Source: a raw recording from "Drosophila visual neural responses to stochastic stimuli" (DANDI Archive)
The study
The authors alter ion channel expression in single cell types of the Drosophila motion-detection circuit and ask how the timing of excitatory and inhibitory inputs relates to the speed tuning of motion detection. Mi1 is an excitatory medulla input to the direction-selective T4 cells.

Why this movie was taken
It is one of many recordings of Mi1 voltage during visual stimulation, in control flies and flies with altered channel expression (e.g. NaChBac). This is a control female (Mi1_ArcLD, no manipulation listed), optic lobe, living, two-photon at 930 nm. The single grey panel shows ArcLight, which dims slightly on depolarisation; signals may be too small to see. The session used visual stimuli, but what was shown in this clip is not stored. Horizontal stripes or uniform flicker are probably stray stimulus light. The clip is an excerpt (raw frames 3193-3972 of 8497), 4 averaged per frame: 195 frames, 0 to 59.69 s, about 0.31 s apart, assuming 13 Hz (a series header says 3 Hz, taken as an error). Frames appear already motion-corrected, which can leave black margins or jumps; 1 px smoothing, fixed contrast, gamma 0.8, enlarged 2x; no bleaching correction. Scale not recorded; orientation may be rotated or mirrored. Not chosen for content; may be uneventful.

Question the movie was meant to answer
How does Mi1 membrane voltage, read from ArcLight fluorescence, vary over time during visual stimulation in a control fly, and does any visible change occur in this clip?

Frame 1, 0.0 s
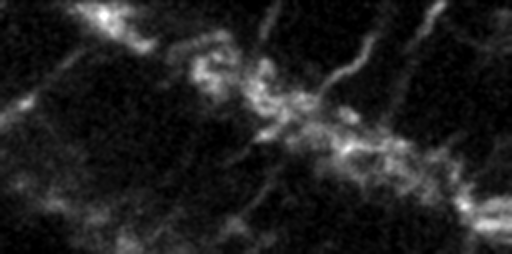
Mi1 neurons repeat once per column across the fly's medulla, each sending a neurite through the neuropil and branching in particular layers, known from anatomy to be M1, M5 and M9-10. In the ON pathway, brightening reduces glutamate release from L1 and so lifts inhibition of Mi1; this sign change needs the glutamate-gated channel GluClα, with GABAergic inhibition through Rdl also contributing (PMC6845231). Mi1 depolarises and releases acetylcholine onto T4 dendrites in M10. Its response timing, set partly by its ion channels, helps determine which speeds T4 prefers. This control recording offers the unmanipulated voltage behaviour against which altered channel expression can be compared.

Here the arbors of neighbouring Mi1 cells interlace into a knotted, nearly continuous layer, while thin neurites run steeply across it on both sides, as expected for columnar processes linking layers. A fainter patchy band lies roughly parallel, probably another Mi1 layer partly out of focus. Because neurites leave both faces of the main band, it could be M5, but depth cannot be assigned securely.

ArcLight sits in the membrane, so bright knots chiefly mark folded, dense or strongly labelled membrane, not hyperpolarised cells. One frame gives no voltage baseline; depolarisation would have to appear later as slight dimming of the same arbors. The processes look continuous and intact.

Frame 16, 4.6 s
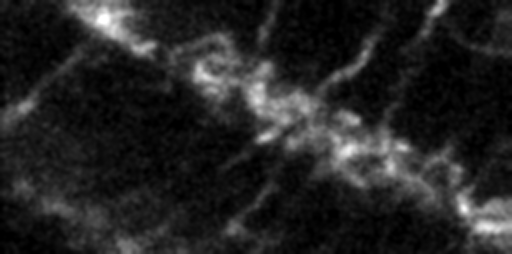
The Mi1 membranes do change brightness together. Arbors, neurites and the fainter band brighten by about 10% in the first second, dim by about 12% by 2.8 s, and after a second dip at 4.0 s recover by 4.6 s. ArcLight dims on depolarisation, so this could be a voltage swing shared by many columns, as whole-field flicker would drive. If the stimulus differed between columns, such unison would be unexpected.

Voltage is not the only reading. In cultured cells under two-photon light, two ArcLight versions dimmed 20-34% for a 100 mV depolarisation (PMC4242678), so a 12% fall would need very roughly 35-60 mV, a lot for a neuron signalling with graded potentials and averaged over 0.3 s. Because every labelled structure scales by a similar fraction, a fluctuation in excitation or detection is at least as likely. Stray stimulus light is not, since it would add a similar amount to dark and bright places.

The shapes of the arbors stay the same. A fine curved process beyond the layer and a looped branch within it look clearer or fainter from frame to frame, no more than expected from noise in such dim membrane, so neither remodelling nor a shift in depth needs to be invoked.

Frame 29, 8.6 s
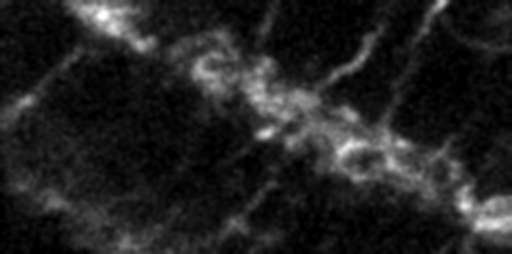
The Mi1 arbors dim together again. They stay bright until about 6.2 s, fade by roughly 12% to a low at 8.0 s, and have regained about half of that by 8.6 s. The brightest knot, the varicosity beside the layer, the neurites and the fainter band all take part, so the dullness of single knots at 8.0 s is mostly this common change rather than a response of one column. Its sign is that of depolarisation, and its unison would suit a stimulus seen by many columns at once; fluctuating excitation would look the same.

By 8.6 s the varicosity shines out more than its neighbours, but only for a moment. The Mi1 branches around the brightest knot form a ring. Its dark centre probably holds unlabelled neurites of other columnar cells, or a trachea, with Mi1 membrane wrapped around it. How clearly the ring reads from one frame to the next varies no more than noise allows, so the arbor was neither rebuilt nor visibly moved.

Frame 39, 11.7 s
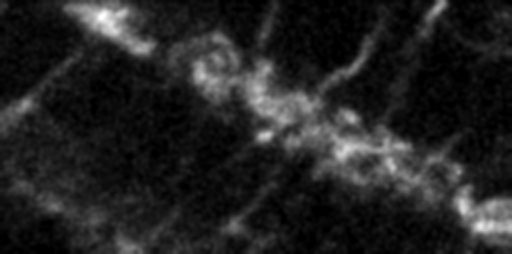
The Mi1 arbors go through another shared swing. They peak near 8.9 s, dim by about 15% to 10.5 s, and recover most of this by 11.7 s. The layers and neurites follow the same course, so the cells either change potential together or share a change in how strongly they are excited. The time course, a second or two each way, is slower than the transient responses of a few hundred milliseconds reported for Mi1, so if it is voltage it would need a slowly varying input.

The wiring is easier to read than the voltage. A thin neurite runs nearly from the main layer to a swelling near the fainter band, supporting the idea that the same columnar cells supply both. An arbor farther along forms a whorl, resembling the ring around the brightest knot. Such rings may be Mi1 branches wrapping other processes in separate columns, though column boundaries are not labelled.

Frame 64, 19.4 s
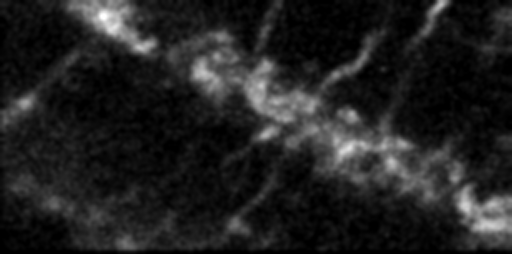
The Mi1 arbors rise and fall together several times. The clearest drop comes between 14.8 and 15.4 s, when they lose about 14%; they climb by about 19% to a peak at 17.8 s and sink again by 19.1 s. Arbors spread along the whole layer, a neurite and the fainter band each lose 11-18% in the first drop, so it cannot be the response of a few columns. Several such swings in succession would suit cells following a whole-field stimulus that keeps changing, with dimming as depolarisation, but an unsteady excitation would also scale all the membranes alike. Once the common change is set aside, the brightest knot keeps its relative strength, leaving nothing that clearly belongs to one column.

A thin neurite leaves the small varicosity toward the fainter band, so the varicosity is probably a swelling where a Mi1 process leaves the layer. It runs roughly parallel to the neighbouring neurite, as columnar cells would. On the opposite face, another neurite reaches the arbors. Processes joining both faces fit M5, without proving it.

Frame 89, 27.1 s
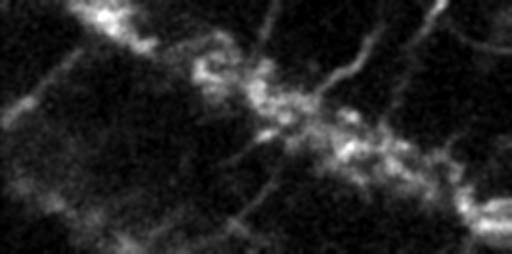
The Mi1 arbors brighten together by about 15% from a low at 20.0 s and then hold a raised level from about 21.5 to 25.2 s, broken by a shallow dip of about 6% at 23.4 s. They dim by roughly 9% by 26.2 s and reach a new peak at 27.1 s. If this is voltage, the raised level means several seconds of relative hyperpolarisation, the response expected of an ON cell during a darker spell, and the later dimming a depolarisation. The stimulus is unknown, and a common change in excitation would look the same, so neither can be claimed.

The anatomy is steady. The swelling where a Mi1 neurite meets the fainter band looks less like a round bouton and more like a junction, with faint thin processes spreading from it. The neurite probably branches there, which strengthens the idea that the fainter band is a second Mi1 layer, though crossing processes could look the same. Main arbors and neurites keep their arrangement, with no sign of damage.

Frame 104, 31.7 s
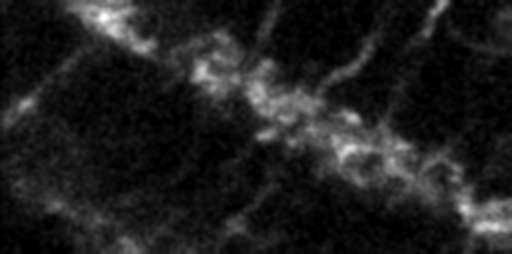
The Mi1 arbors swing strongly together. They dim by about 15% from 27.1 to 29.2 s, brighten to a peak at 30.8 s, then lose about 17% within 0.9 s to a low at 31.7 s. In that last drop arbors along the layer fall by 10-19%, and a neurite and the fainter band by about 20%. The brightest knot and varicosity are therefore dull at 28.6 and 31.7 s chiefly because everything is. A shared depolarisation would have this sign, but the fall is large for a graded Mi1 response, so a change in excitation remains at least as likely.

The arbors' outlines do not give way as they dim: their contrast relative to their own brightness is unchanged, which loss of focus would not allow. The thin neurites look clear near the peak and faint at the low largely because their signal scales with the rest. A ring around the brightest knot and a second ring farther along the layer are both distinct at 31.7 s. Repeated rings would suit Mi1 branches arranged around other processes in neighbouring columns, though no column marker confirms that.

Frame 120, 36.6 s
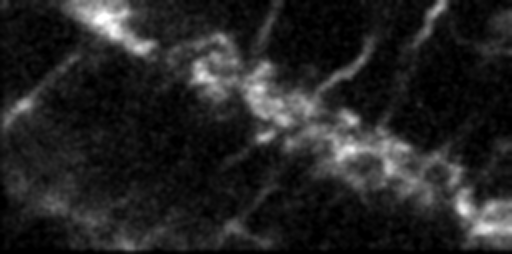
The Mi1 arbors recover together from their low at 31.7 s, gaining about 14% by 32.6 s. They settle about 8% lower from 33.5 to 35.7 s, then brighten by about 13% to 36.6 s. A shared depolarisation lasting some two seconds would give the same dim stretch, but so would weaker excitation. The patches of the fainter band lose definition near 35 s because they too are dimmed, not because that layer responds on its own.

The junction at the fainter band gives one advance in the wiring: by 36.6 s it shows a distinct thin arm running along the band. This strengthens the case that a Mi1 neurite branches there, although a crossing process is still possible.

At 36.6 s the process trailing from the varicosity and both rings are all visible together. These parts do not replace one another as they would if the imaging plane moved between two depths; they gain clarity together as the membranes brighten. The arbors keep their arrangement.

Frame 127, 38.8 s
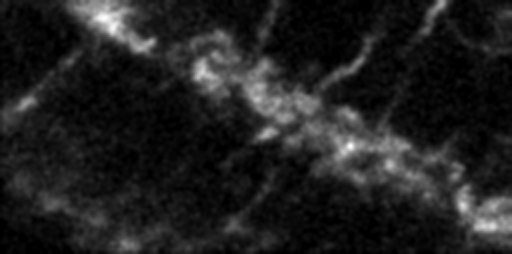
The Mi1 arbors stay bright to 38.2 s and then dim by about 12% within 0.3 s, remaining low at 38.8 s. Arbors along the layer fall by 10-12%, a neurite and the fainter band by about 17%. This abrupt, shared step has the sign of depolarisation and is quick enough for Mi1, whose light responses develop in tens to hundreds of milliseconds; an abrupt change in excitation would do the same. The brightest knot stands out as a compact spot at 38.8 s while the nearby branches are duller. That one-frame difference cannot be told from noise.

The second ring looks sharper in some frames than in others at 36.6-38.5 s. Those differences follow no course from frame to frame, so they are what photon noise does to fine dim branches and give no evidence that the brain was nudged or the branches rebuilt.

The thin arm at the fainter band's junction is hard to see in the dimmed frames while the neurite leading there remains visible. A faint process is lost first when everything dims, so this does not count against branching.

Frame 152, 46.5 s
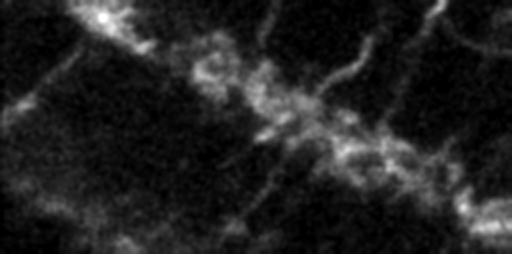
The Mi1 arbors keep fluctuating in step: they brighten by 13% to 40.0 s, drop by about as much at 40.6-40.9 s, peak again at 42.2 s, dip at 43.1 s, and rise once more at 44.3 s. Bright spells recur every two to four seconds without a strict rhythm. Cells driven together by an irregular whole-field stimulus could do this, as could unsteady excitation. The brightest knot changes from a compact spot to an angled branch and the corner of a ring, but such changes of outline come and go at random between frames and are no sign of a different slice through the membrane.

The neurites give the clearer result. One runs unbroken from the main layer to the junction at the fainter band, which strengthens the case that Mi1 processes link the two. It roughly lines up with the kinked neurite entering the opposite face, so both may belong to one Mi1 cell that branches as it passes through, as expected at M5. The tangle between them prevents tracing that directly.

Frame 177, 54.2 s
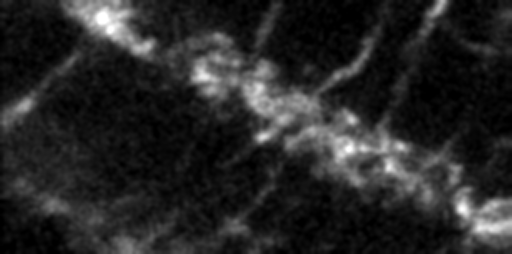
The Mi1 arbors make their widest shared swing so far. They peak at 48.0-48.3 s, dim by about 14% by 50.2 s, recover partly, fall to a low at 52.3 s, then brighten by about 30% to 54.2 s. As voltage, the dim frames would be depolarisation and the peak hyperpolarisation. A 30% rise is close to what ArcLight gives in cultured cells for about 100 mV (PMC4242678), more than graded Mi1 potentials should supply, so at least part of the swing probably comes from how strongly the indicator was excited or detected. Focus is a poor explanation, because the arbors' relative contrast is no better at the peak. Fine branches, including a curved one facing the fainter band, look crisper mainly because there is more light.

The neurites hint at a second link between the layers. A thin process rises from the fainter band, clearest at 47.7 s and again at 54.2 s, roughly in line with the process trailing from the varicosity. They could be pieces of one Mi1 neurite parallel to the one reaching the junction, as columnar wiring predicts, but a dark gap separates them and leaves that unproven.

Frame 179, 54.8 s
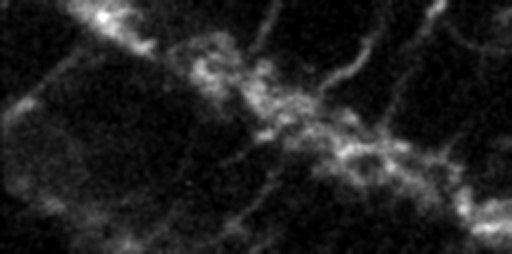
The Mi1 arbors dim together by about 17% in 0.6 s, one of the steepest falls in the recording so far and in the direction expected of depolarisation. Arbors all along the layer lose 14-18%, the kinked neurite entering the opposite face 14%, and the fainter band about 20%. Mi1 can respond this fast, and whole-field brightening would depolarise all columns at once. Yet with the 20-34% per 100 mV found in cultured cells (PMC4242678), 17% would mean very roughly 50-85 mV, so weaker excitation probably accounts for much of the drop and a real depolarisation may be mixed in.

Movement is the weaker explanation here. The arbors' contrast relative to their brightness does not change as they dim. The curved branch facing the fainter band becomes less distinct and the ring's dark centre looks wider, but these one-frame changes are within the noise of fine branches. The process trailing from the varicosity still stops short of the fainter band, so the link between the layers is neither strengthened nor weakened.

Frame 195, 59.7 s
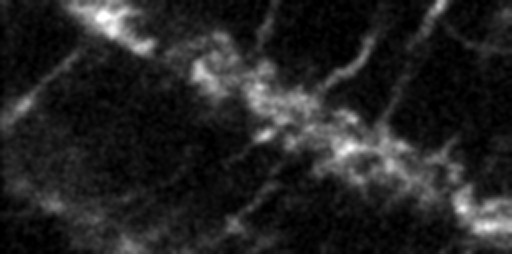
The Mi1 arbors complete a deep shared dip and then make another. They are at their dimmest at 55.4-55.7 s, about 24% below the peak at 54.2 s, recover by 56.3-56.6 s, and fall again at 58.5 s before brightening to 59.7 s. Dimming is the sign of depolarisation, but 24% would ask roughly 70-120 mV of Mi1 (PMC4242678), which voltage alone is unlikely to supply. Rings and neurites look blurred in these frames because less light reaches them; their relative contrast is unchanged, so a nudge of the tissue is not needed. The process rising from the fainter band becomes faint as well, and the second link between layers stays unproven.

Over the minute, the Mi1 cells keep their architecture while their fluorescence rises and falls in unison, usually by 10-17%, with no lasting shift. Another recording from the same fly does the same, whereas three other control flies show it much less. That fits either whole-field responses or unsteady excitation in this fly's session. The stimulus record, or a voltage-insensitive reference in the same cells, would decide.

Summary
Mi1 neurons carry ON signals through each medulla column. From other work, brightening lifts glutamatergic inhibition that begins at L1, with GABAergic inhibition also involved (PMC6845231); Mi1 then depolarises and excites T4 with a timing that helps set its speed tuning. Here neighbouring Mi1 arbors form a knotted layer, possibly M5, with neurites leaving both faces and a fainter parallel band that is probably another Mi1 layer.

The arbors kept this architecture from 0 to 59.7 s, but their ArcLight signal was not steady. Arbors, neurites and the fainter band rose and fell together, usually by 10-17% over one to two seconds, with steep falls at 14.8-15.4, 30.8-31.7 and 38.2-38.5 s. The largest fall, about 24%, ran from 54.2 to 55.4 s. All structures scaled by a similar fraction and kept their relative contrast, so movement and focus do not explain it. There was no lasting shift in level. A neurite runs unbroken from the main layer to a junction at the fainter band throughout, supporting a link between the two.

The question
The movie shows a clear shared change in ArcLight fluorescence but does not establish how Mi1 voltage varies. If the changes are voltage, the dips are depolarisations common to many columns, as a whole-field stimulus would cause. Two ArcLight versions dim 20-34% per 100 mV in cultured cells (PMC4242678), so the larger swings would need more voltage than graded Mi1 potentials should supply, and a fluctuation in excitation or detection probably contributes. A second recording from this fly shows the same unison, while three other control flies show much less. Stray light is unlikely, because dark areas did not gain as much as bright ones. After the common change is set aside, no response belonging to single columns stands out. The stimulus record, or a voltage-insensitive reference in the same cells, is needed.

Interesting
1. The shared swings follow one another irregularly, two to four seconds apart, slower than the brief responses reported for Mi1. They may be whole-field driven activity or unsteady excitation; I am sure they are real and unsure of the cause. Imaging a voltage-insensitive red membrane marker alongside ArcLight, with and without the stimulus, would test this.

2. Mi1 branches form at least two neighbouring rings that persist through the minute (for example 31.7, 36.6 s). They may surround other columnar neurites or a trachea, giving repeated contact sites. I am fairly sure the rings are real and unsure what they enclose. Labelling single Mi1 cells with column or tracheal markers, or checking an electron-microscopy connectome, would test this.

3. A varicosity persists where a process leaves the layer, and a swelling persists where another neurite meets the fainter band. They could hold synapses or mitochondria, or simply be branch points. The structures are fairly certain, their function is a guess. Mi1-specific Brp-short and mitochondrial labels would distinguish these.

